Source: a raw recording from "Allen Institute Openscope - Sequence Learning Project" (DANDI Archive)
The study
Head-fixed mice on a running wheel passively watch three 2 s natural movie clips (A, B, C) while multi-plane two-photon imaging covers four visual areas at two depths each. Random-order sessions precede and follow training in the fixed order A-B-C. The study asks whether cortical neurons come to predict a learned sequence.

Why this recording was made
It is one of many, from a random-order session with no earlier training on record, and was not chosen for what it shows. Awake female mouse 677038, 92 days old (Cux2-CreERT2;Camk2a-tTA;Ai93), 16 min into the session; lateromedial visual cortex (LM), 175 µm deep. GCaMP6f in upper-layer excitatory neurons brightens when a cell fires. Left: fluorescence. Right: same field as dF/F against each pixel's clip median, 0 to +36%; decreases appear black and flickering speckle is noise. 142 frames, about 0.42 s apart (4 raw frames averaged), 1.21 µm per pixel; motion-corrected, smoothed, one plane. Running speed 0 throughout. Stimuli change every 2 s; from 0.8 s: grey, A, A, grey, C, grey, B, grey, C, C, grey, grey, B, grey, B, B, C, grey, C, A, grey, B, A, C, C, A, A, C, B, grey (C before 0.8 s).
Question: which cells, if any, change brightness, when, and does this relate to the clips or grey screen?

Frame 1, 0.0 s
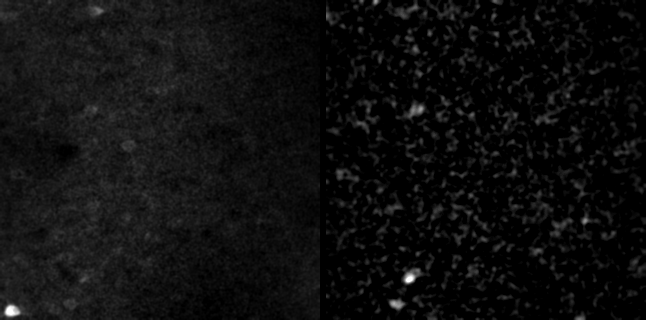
These are layer 2/3 excitatory neurons in LM, a higher visual area that receives strong input from primary visual cortex. When a neuron spikes, calcium enters through voltage-gated channels and binds GCaMP6f, which brightens within tens to hundreds of milliseconds and then fades over several hundred. Each soma therefore reports its recent firing, while the diffuse haze is mostly unresolved dendrites and axons. The random order of clips and grey lets us ask whether a neuron follows one clip, any change of scene or neither. With no earlier training on record, it gives a baseline rather than a test of learned prediction.

Right now, in the last second of clip C, activity is sparse, as is usual in this layer. One small soma is clearly above its median in dF/F. A ring-shaped neighbour about 35 µm away is more modestly raised, and a third cell much farther off is weakly raised. Given GCaMP6f's decay, the clearest cell probably fired during C, but a single frame cannot link it to the clip. The brightest soma, at the tissue edge, is near its own median, so its brightness probably reflects high indicator level or sustained calcium rather than a new burst. Another ring-shaped soma also sits at baseline; its dark centre fits GCaMP excluded from the nucleus.

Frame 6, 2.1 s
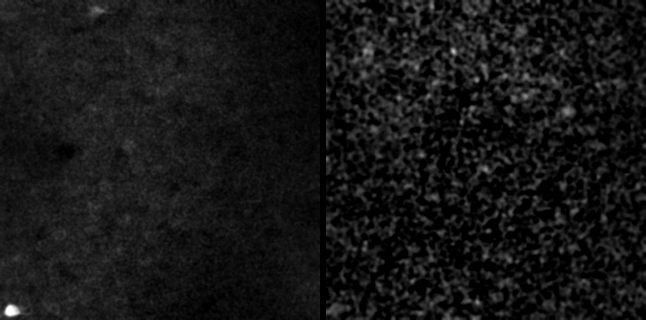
The cells active late in clip C fall silent within about one frame, and different cells briefly take their place. By 0.4 s the clearest soma and the third, distant cell are back near their medians, and the ring-shaped neighbour is only faintly raised. This fits a few spikes followed by GCaMP6f decay as calcium is pumped out. At 0.4 s, still in C, a soma on the far side of the field brightens for a single frame. Another, on the same side as the bright edge cell, rises and stays up at 0.8 s as grey begins. Because it rose before the switch, grey did not trigger it.

Grey itself brings no strong firing: only scattered weak spots appear, and one soma is modestly raised by 2.1 s. At 2.1 s the haze also rises by about 3%, most in one part of the field. Its patchiness, in an unchanging grey scene, suggests local activity in dendrites and axons. Fine structure stays as sharp as before, so a large focus shift is unlikely, though a small one cannot be excluded. The edge soma stays steady, so it still shows no burst.

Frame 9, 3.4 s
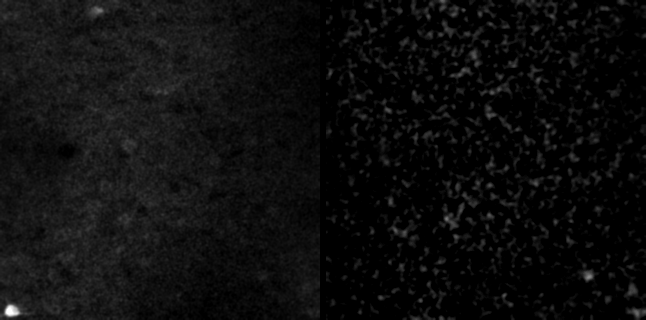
A few somata change as grey gives way to clip A at 2.8 s, but they do not act together. At 2.5 s, still in grey, a small spot about 60 µm from the upper soma brightens sharply, as does a structure cut by the field edge. Both are weaker at 2.9 s and gone by 3.4 s, a decay GCaMP6f could give after a brief burst. The soma that was modestly raised at 2.1 s stays up at 2.5 s, then fades. These cells fired without a scene change, so they are probably spontaneous or internally driven.

At 2.9 s a different soma rises, then nearly returns to its median. By 3.4 s, well into A, a ring-shaped soma is faintly up. It is the cell that flashed late in C at 0.4 s, so if A drives it, it is not the only clip that does. One presentation cannot separate such responses from spontaneous firing.

The haze falls back by 3.4 s without any clear change in the sharpness of resolved structure. This fits activity in dendrites and axons subsiding better than the plane moving back into focus.

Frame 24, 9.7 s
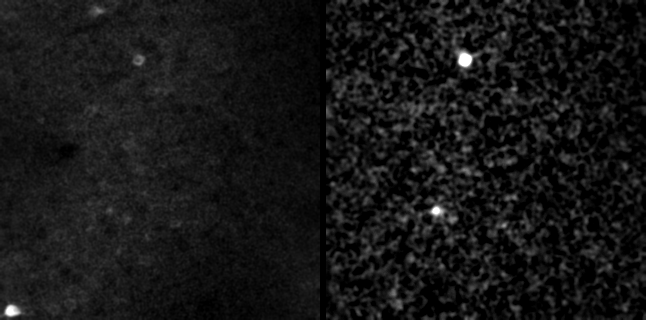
Clip A recruits a similar small series of neurons at each of its two showings, which makes it a likely driver of them. One ring soma fires strongly at 3.8–4.2 s, 1.0–1.4 s into the first A, and again at 5.9 s, 1.1 s into the second. A central soma is weak 1.0 s into the first A and strong at 5.5–5.9 s, 0.7–1.1 s into the second. Two more rise together about 1.4–1.5 s into both, at 4.2 and 6.3 s. Firing at similar passages twice is suggestive, though two showings could still be coincidence.

Response size varies. The ring soma that was faint 0.6 s into the first A is strong at 5.5 s, 0.7 s into the second, and another soma that is strong at 5.5–5.9 s was silent at that point before. One soma modestly up at 6.7 s, as A ends, is still up at 7.1 s, early in grey.

In grey, at 7.6 and 8.4 s, no soma is clearly up. At 9.7 s, 0.9 s into C, a ring soma and a smaller, distant spot are bright, neither of them active in A. So far scenes probably drive more firing than grey, though some cells brightened in the earlier grey. The edge soma remains steady.

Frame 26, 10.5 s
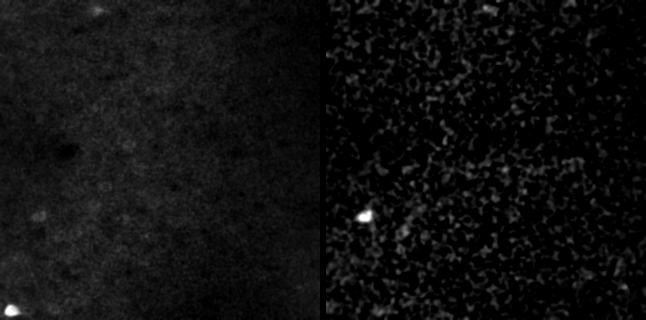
Firing passes from one cell to another within clip C, each active only briefly. The ring soma that was bright 0.9 s into C is down to about 23% dF/F by 10.1 s, from at least 36%, and is near its median by 10.5 s. That stepwise fall fits a short burst ending, with calcium being pumped out and GCaMP6f releasing what it had bound. The smaller spot is essentially gone by 10.1 s; its size suggests a process or the edge of a soma.

At 10.5 s, 1.7 s into C, a different soma, on the same side as the edge cell, brightens sharply from almost nothing at 10.1 s. C is still playing, so the coming grey cannot have triggered it. It is the same cell that rose at 0.4–0.8 s, about 1.6 s into the earlier C and just after, as its position and elongated profile match. A late passage of C probably drives it, though two showings could still coincide by chance. The edge soma remains steady.

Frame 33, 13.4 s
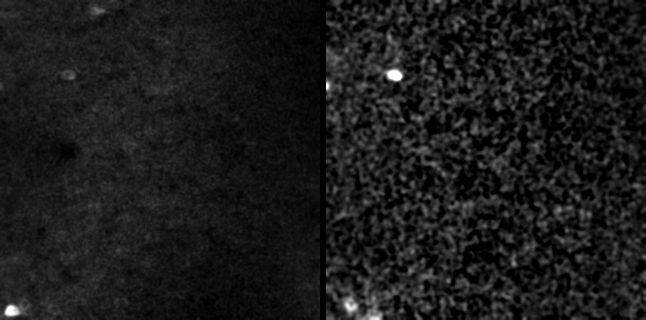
The population falls quiet in grey, then a new small set of neurons fires as clip B begins. At 10.9 s the late-C soma is fading and two others are moderately up, with weaker signals nearby. Grey had begun only about 0.1 s before, so these cells could reflect the end of C or the switch to grey. All are back near their medians by 11.3 s, and none is clearly up at 11.8 or 12.6 s. This strengthens the idea that grey drives little firing here.

At 13.0 s, 0.2 s into B, a few small spots rise modestly. Most are gone by 13.4 s, when a ring-shaped soma brightens strongly, probably from a burst driven by B's opening. Two structures beside the steady edge soma and one cut by the field edge are also up. The haze rises broadly too, consistent with shared visual input to dendrites and axons, though a focus shift could contribute. B needs repeating to establish selectivity.

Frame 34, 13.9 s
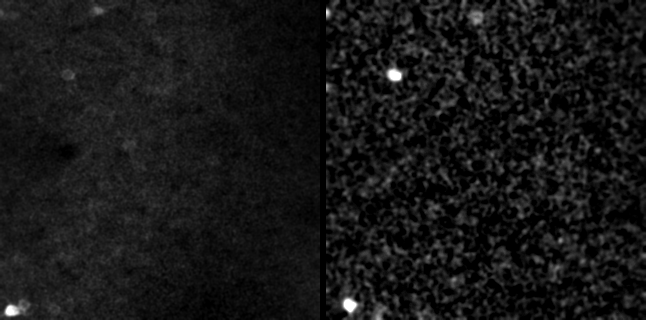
Clip B keeps one neuron active and draws a second up to full strength as its opening moves on. At 13.9 s, 1.1 s into B, the ring-shaped soma that lit up at 13.4 s is still strongly raised. It probably kept spiking or had a large burst whose GCaMP6f signal is still decaying; the dF/F display tops out at 36%, so a moderate decline would not show.

The structure beside the steady edge soma climbs to the display ceiling and now resolves as its own ring-shaped cell, so this is a neighbour firing, not spillover from the edge soma. Because it was already faint at 13.0 s and moderate at 13.4 s, it began no later than the ring soma but built up more slowly, as repeated spiking would do.

A distant soma rises weakly and a second cell cut by the field edge appears, while the other structure near the edge soma and the first edge-cut one fade. The haze also falls back, so any shared input at B's onset was brief.

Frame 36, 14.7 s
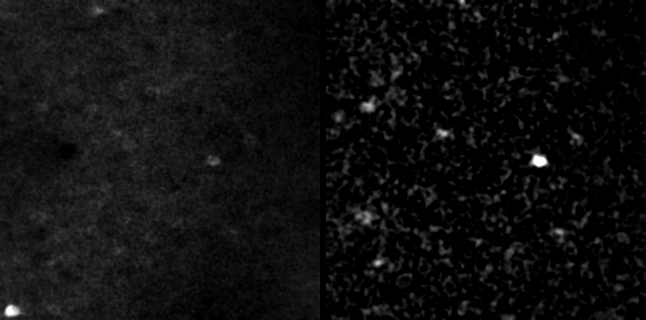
Clip B now engages a third neuron as its first responders go quiet, so firing again passes between cells within one clip. A soma with no clear signal at 13.9 s is strongly raised by 14.3 s, 1.5 s into B, and stays so at 14.7 s. It probably fired a burst or kept spiking, and because B runs until 14.8 s, the coming grey did not trigger it.

The ring-shaped soma from B's opening drops to about 22% dF/F at 14.3 s and is near its median by 14.7 s, as expected when spiking stops and calcium is cleared. The edge soma's neighbour falls from strong to a weak residue of about 10% at 14.3 s and is gone by 14.7 s. This is a quick decay, but one a short burst could give.

A few other structures rise modestly at 14.3 s; one near the field's centre persists at 14.7 s, when a few more appear. Different passages of B probably drive different cells, but only a repeat can test that. The haze falls further, so this activity is not field-wide.

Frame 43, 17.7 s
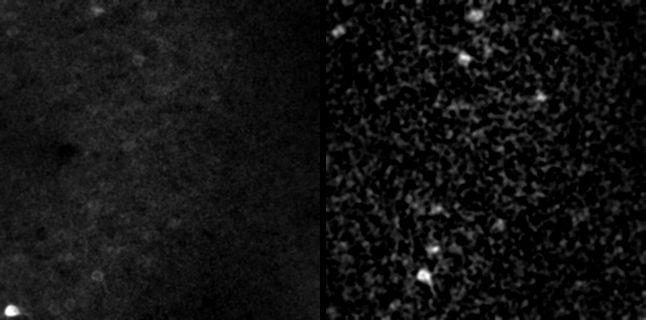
The local population goes nearly silent in grey, then clip C recruits neurons again, including one seen before. The late-B soma leaves only a weak residue at 15.1 s and is at its median by 15.6 s, as expected once spiking stops and calcium is cleared. No soma is clearly up from 15.1 to 16.0 s, and the haze is low, so dendrites and axons are probably quieter too.

At 16.8 s, right at the switch to C, one soma is strongly raised; it fades by 17.2 s and is gone by 17.7 s. This looks like a brief burst, but whether it was spontaneous firing late in grey or a very fast onset response is unclear.

At 17.7 s, 0.9 s into C, the ring soma that was bright at the same point in C at 9.7 s is raised again, to about 23% dF/F. A passage of C probably drives it. A different ring soma is more strongly up, and its thin process, probably a dendrite, is also raised, while several scattered cells rise more modestly. Haze rises from 17.2 s, consistent with returning visual input. The edge soma remains steady.

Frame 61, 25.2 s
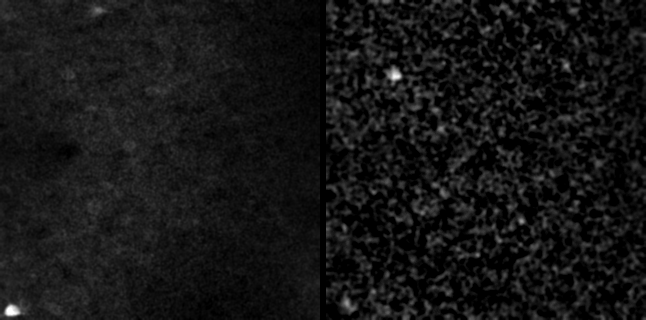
The late-C neuron fires in two successive showings of C, while other cells fire with no scene at all, so grey does not simply silence this population. The late-C soma of 0.4 and 10.5 s is strong at 18.5–18.9 s, as one C gives way to the next, falls to baseline, then is strong again at 20.6–21.0 s, at the end of the second C. Four showings now place its firing near the clip's end. The mid-C ring soma also returns at 19.8 s, 1.0 s into the second C, as another soma fires strongly.

In grey, the soma that fired at 16.8 s is up again at 21.9 s, away from any switch. A soma near the field's centre is then strong at 22.3–22.7 s, well before the grey repeats, so this is probably spontaneous or internally driven. As it fades, a corner soma peaks at 23.5 s and is still up at 24.0 s. That cell was also weakly raised in C at 17.7 s.

At 25.2 s, 0.4 s into B, the ring soma of the first B's opening brightens, and the edge cell's neighbour rises weakly with it. Haze is low in C at 20.2 s and higher by 24.0 s in grey, so it does not simply track visual input.

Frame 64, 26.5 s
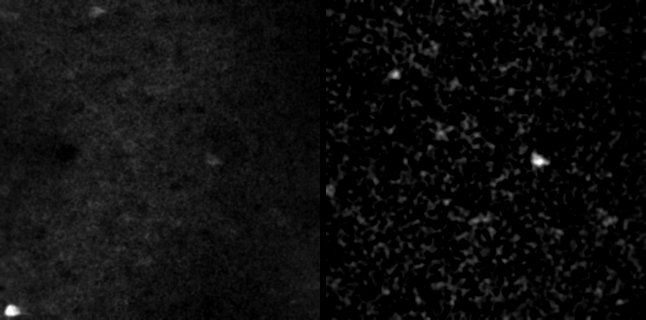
The second showing of B drives a relay through the same two neurons as the first: one soma fires early and another takes over late. The cell already rising at 25.2 s peaks by 25.6 s, 0.8 s into B, as a clear ring, so this is cytoplasmic calcium in a soma rather than haze. It stays strong at 26.1 s and is modest by 26.5 s, probably a short burst followed by calcium clearance and GCaMP6f decay.

A distant soma then jumps from nothing visible to strongly raised at 26.5 s, 1.7 s into B and before the grey switch. In the first B, the ring soma was likewise strong at 0.6–1.1 s and falling by 1.5 s, when the second cell lit up. Both signals come from the same positions in the two showings, so different passages of B probably drive these cells reproducibly.

The edge soma's neighbour shows only a weak, brief rise, so its first response repeats poorly in size. The central soma that was modest late in the first B is only faint now. Haze falls late in B, as before.

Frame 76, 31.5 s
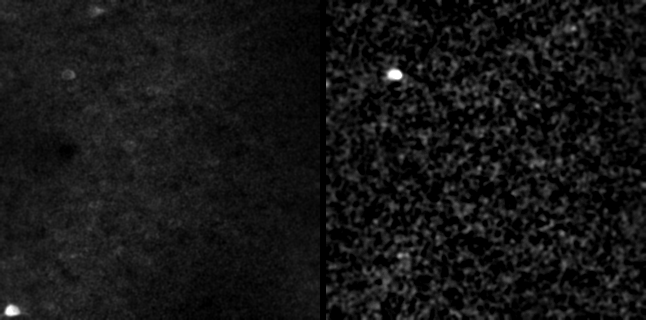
Clip B now drives the same relay again, which strengthens the case that individual neurons follow particular passages of it. The local population is silent in grey at 27.3 and 28.2 s. By 29.4 s, 0.6 s into the next B, the early ring soma is strongly raised together with the edge cell's neighbour, which also fired early in the first B. The ring soma is near its median by 30.7 s and strong again at 31.5 s, 0.7 s into the back-to-back B. One cell has now responded in four straight showings.

The late responder also returns: modest at 29.8 s, strong at 30.3–30.7 s and off at 31.5 s, though it rises somewhat earlier this time. The central soma that was modest late in the first B and faint at 26.5 s fires strongly at 30.7 s, so its timing repeats while its size varies.

The edge cell's neighbour stays silent in the back-to-back B. Haze rises at 29.8 and 31.5 s, a similar point in B, favouring shared visual input over focus drift, although light from the screen could contribute.

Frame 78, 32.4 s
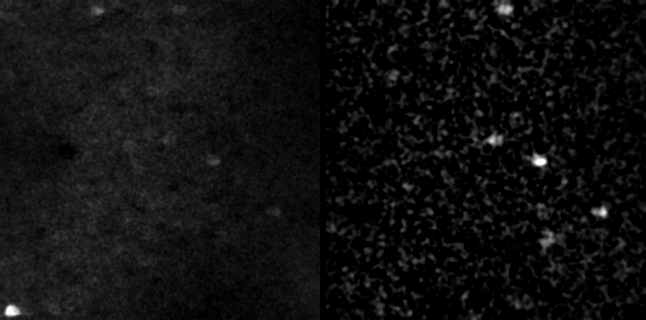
Clip B again passes firing from an early responder to later ones, even though this showing follows another B without a grey gap. The early ring soma stays strong at 31.9 s, 1.1 s into B, then leaves only a faint residue at 32.4 s. Its response has not obviously adapted to the immediate repeat, though the 36% display ceiling could hide a modest reduction.

At 31.9 s a soma on the far side of the field fires strongly; it is already weaker by 32.4 s, as expected after a short burst. The late responder itself climbs from weak to strong by 32.4 s, 1.6 s into B, at the same position as in the three earlier showings. Its repeat alongside the early cell makes the relay hard to explain by chance. A neighbouring structure and one at the field edge rise moderately too. All of this precedes the switch to C at 32.8 s, so C did not cause it.

Haze falls late in B once more, which supports input locked to the clip, although screen light remains possible.

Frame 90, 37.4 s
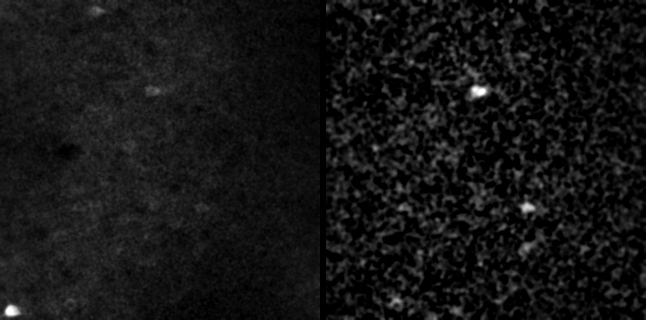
Clip C again recruits neurons in turn, and the population falls quiet in grey. By 33.2 s, 0.4 s into C, the late-B cells have returned to baseline, so their firing does not carry over. At 33.6 s, 0.8 s into C, two far-apart somata are strongly raised; one of them is the ring soma that was modestly up in C at 0.0 s. Both fade as two other somata, one ring-shaped, become strong at 34.0 s, 1.2 s in, and these are silent by 34.9 s. Each burst thus lasts about one frame.

At 34.9 s, just after C ends, another soma on the edge cell's side is bright. Its weaker neighbour is the late-C cell, here giving one of its smaller responses. The grey switch is only 0.1 s old, so this probably reflects the end of C. The mid-C ring soma of 9.7 s, by contrast, is barely detectable in this showing.

No soma is up at 35.7 or 36.6 s. By 37.4 s, 0.6 s into the next C, two different somata and the haze are up, consistent with renewed visual drive, although screen light could add to the haze.

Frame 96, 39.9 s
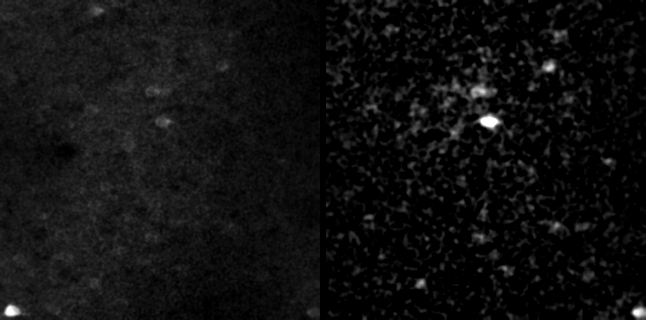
Clip C passes firing through neurons that have followed it before, and clip A then recruits a largely different set. The soma active at 37.4 s is near its median by 37.8 s, 1.0 s into C, as the mid-C ring soma of 9.7 and 17.7 s brightens. A ring soma beside the edge cell is strong at 37.8–38.2 s and falling by 38.7 s. Its neighbour about 20 µm away, which fired in C at 33.6 s, then becomes strong, 1.9 s into C. The late-C soma is strong at 38.7 s too, so both mid- and late-C responses now repeat in the same cells.

After A begins at 38.8 s, the neighbouring pair leaves only faint residues, consistent with GCaMP6f decay. A corner soma is strong at 39.5 s, 0.7 s into A, and still raised at 39.9 s. The central soma that fired in the second A climbs from weak to strong at 39.9 s, 1.1 s in, and another soma strong in that earlier A is raised at 39.5–39.9 s. A probably drives these two repeatedly. The soma from 37.4 s is modestly raised again, which argues against strict C selectivity. The edge soma stays steady.

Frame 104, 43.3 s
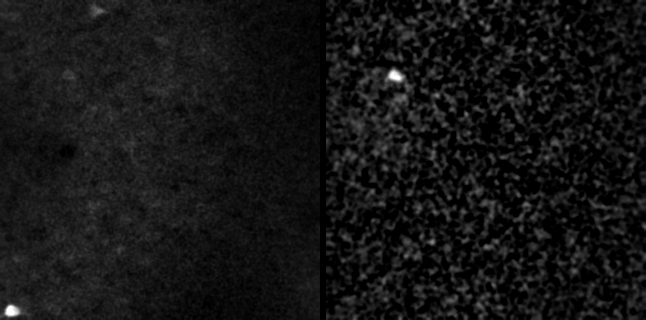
The population runs down late in clip A, falls quiet in grey, and fires again as B starts. At 40.3 s, 1.5 s into A, the cell near the centre and its neighbour have dropped to weak residues and the corner soma is at baseline. Because A still has half a second to run, their spiking probably followed an earlier passage rather than the clip as a whole. A drop this steep within one frame is quick but possible for GCaMP6f after a short burst.

In grey, from 41.2 to 42.0 s, no soma is clearly up; only a faint spot remains near the corner at first, and the haze is low.

At 42.9 s, just after B begins, no cell has responded yet. By 43.3 s, 0.5 s into B, the early ring soma is strongly raised, at the same position and timing as in the four earlier showings of B. That makes driving by an early passage of the clip much more likely than chance. Haze rises broadly with it, as in earlier Bs, consistent with renewed visual input, though screen light could add. The edge soma stays steady.

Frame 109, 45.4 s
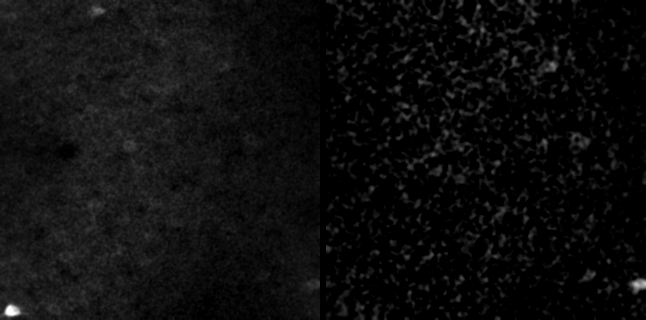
Clip B again hands firing from the early responder to later ones, though the main late responder is weak this time, and the switch to A ends that activity. The early ring soma stays strong through 44.1 s, 1.3 s into B, then is modest by 44.6 s and near its median by 45.0 s. Because it fades while B still plays, its spiking probably follows an early passage of the clip.

At 44.6 s, 1.8 s into B, the central soma that fired late in B at 30.7 s is strong, with a faint streak beside it that may be a dendrite. The other late responder reaches only about 10% dF/F, so the two vary in size independently. A ring soma near the edge cell also rises, but it is the one that fired in C at 38.2 s, not the neighbour that fired early in the first B. The central soma leaves only a small residue at 45.0 s and is silent by 45.4 s.

A cell cut by the field edge near a corner rises at 45.0 s, 0.2 s into A, and stays up at 45.4 s. The end of B could have driven it.

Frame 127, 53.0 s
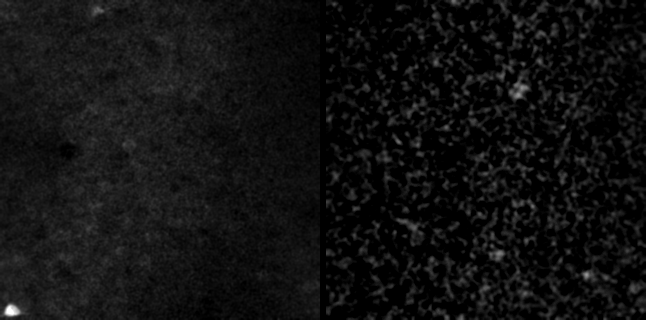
Clip A brings back its own set of neurons in this showing and the next, which makes A a likely driver of several cells. At 45.8 s, 1.0 s into A, the ring soma that fired 1.0–1.4 s into the first two As is strong with a second soma, and by 46.2 s two more have joined at their earlier late-A timing. Several return at 52.1 s, 1.3 s into the next A. The small soma in the corner opposite the edge cell is modest at 46.2–46.7 s, strong at 52.5 s, late in one A, and only weakly up at 53.0 s, probably a residue. Its flash in C at 0.4 s shows it is not exclusive to A.

Between these, C recruits its familiar cells. The mid-C ring soma is strong at 47.9 s, 1.1 s in, and weak in the next C. The ring soma near the edge cell that fired in C at 33.6 and 38.7 s is strong at 47.5 s and again at 49.6–50.0 s, about 0.7–0.8 s into each C, a clear repeat. The late-C soma does not fire in either showing. A central A cell also rises moderately in C at 48.3 s.

Haze is higher early in the second C and low late, without grey intervening, so it follows clip content or screen light rather than clip versus grey.

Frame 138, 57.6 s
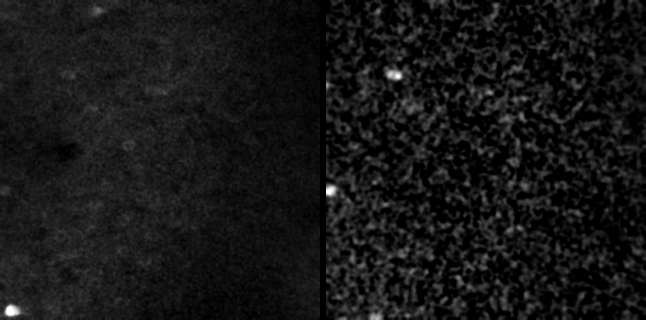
Firing moves through separate groups as A gives way to C and then B, and each group contains cells that fired in that clip before. The small corner soma fires strongly at 53.4 s, 0.6 s into A. At 53.8 s, 1.0 s in, two somata are strongly raised: the central cell that fired at this point in earlier As, and one beside a dark profile, probably a blood vessel, that fired in A at 45.8 and 52.1 s. Both are near baseline by 54.6 s, as haze reaches its low late in A.

In C, a soma about 35 µm from the small corner cell is strong at 55.5 and 55.9 s, as it was 0.8 s into C at 33.6 s. The mid-C ring soma joins it at 55.9 s, with several smaller structures. By 56.7 s most are quiet and the late-C soma is up, 1.9 s in. The small corner cell is weakly up again then, so A is its preferred clip rather than its only one.

At 57.6 s, 0.8 s into B, the early ring soma and an edge-cut cell fire strongly with higher haze, the sixth showing of B in which this ring soma responds.

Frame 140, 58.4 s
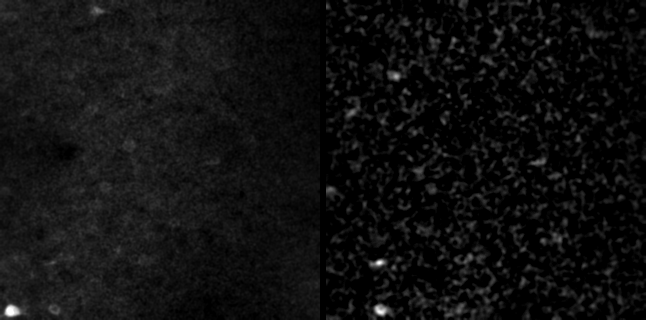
Clip B again passes firing from an early group to a later one, all before grey returns at 58.8 s. The early ring soma and the edge-cut cell strengthen to 58.0 s, 1.2 s into B, when a third soma about 50 µm from the ring soma joins for a single frame. By 58.4 s the third is at its median and the other two leave weak residues. Such a steep joint fall suggests spiking stopped as the passage ended, although a small focus change could have sharpened it for the edge-cut cell.

At 58.4 s, 1.6 s into B, a ring soma beside the edge cell and a small, flattened structure near it are strongly raised. This is the ring soma that rose late in the 43–45 s B, but it fired more strongly in C at 38 s, so it is not selective for B. The late responder of the earlier Bs barely rises this time. Haze falls late in B once more. The edge soma stays steady.

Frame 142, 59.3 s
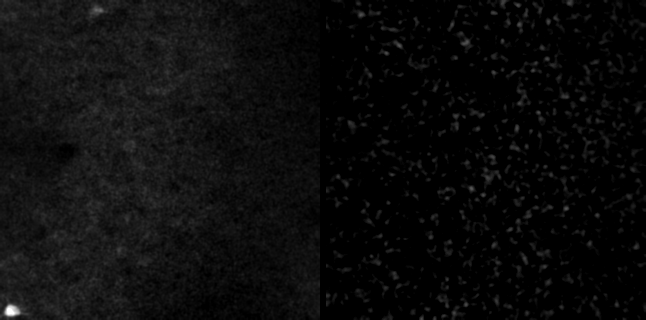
The population hands off once more at the very end of B, then goes silent in grey. At 58.8 s, right at the switch, a soma near the dark, probable vessel profile is moderately raised, having shown no clear signal at 58.4 s. The same spot rose 1.9 s into the first B. Visual signals need tens of milliseconds to reach LM and each frame averages about 0.4 s, so this burst more probably belongs to B's last moments than to grey onset.

The edge cell's neighbour is down to a weak residue by then, and the flattened structure is already gone. By 59.3 s, 0.5 s into grey, no soma is clearly up and the haze is lower, consistent with reduced input or screen light. The edge soma stays steady.

Overall, brief, sparse bursts occur mostly during clips. B's early ring soma, which answered all six showings, is the best-supported link to content, but small sets of cells also returned repeatedly in A and in C at their own points in the clip. Response sizes varied between showings, some cells fired in more than one clip, and at least one fired strongly in mid-grey.

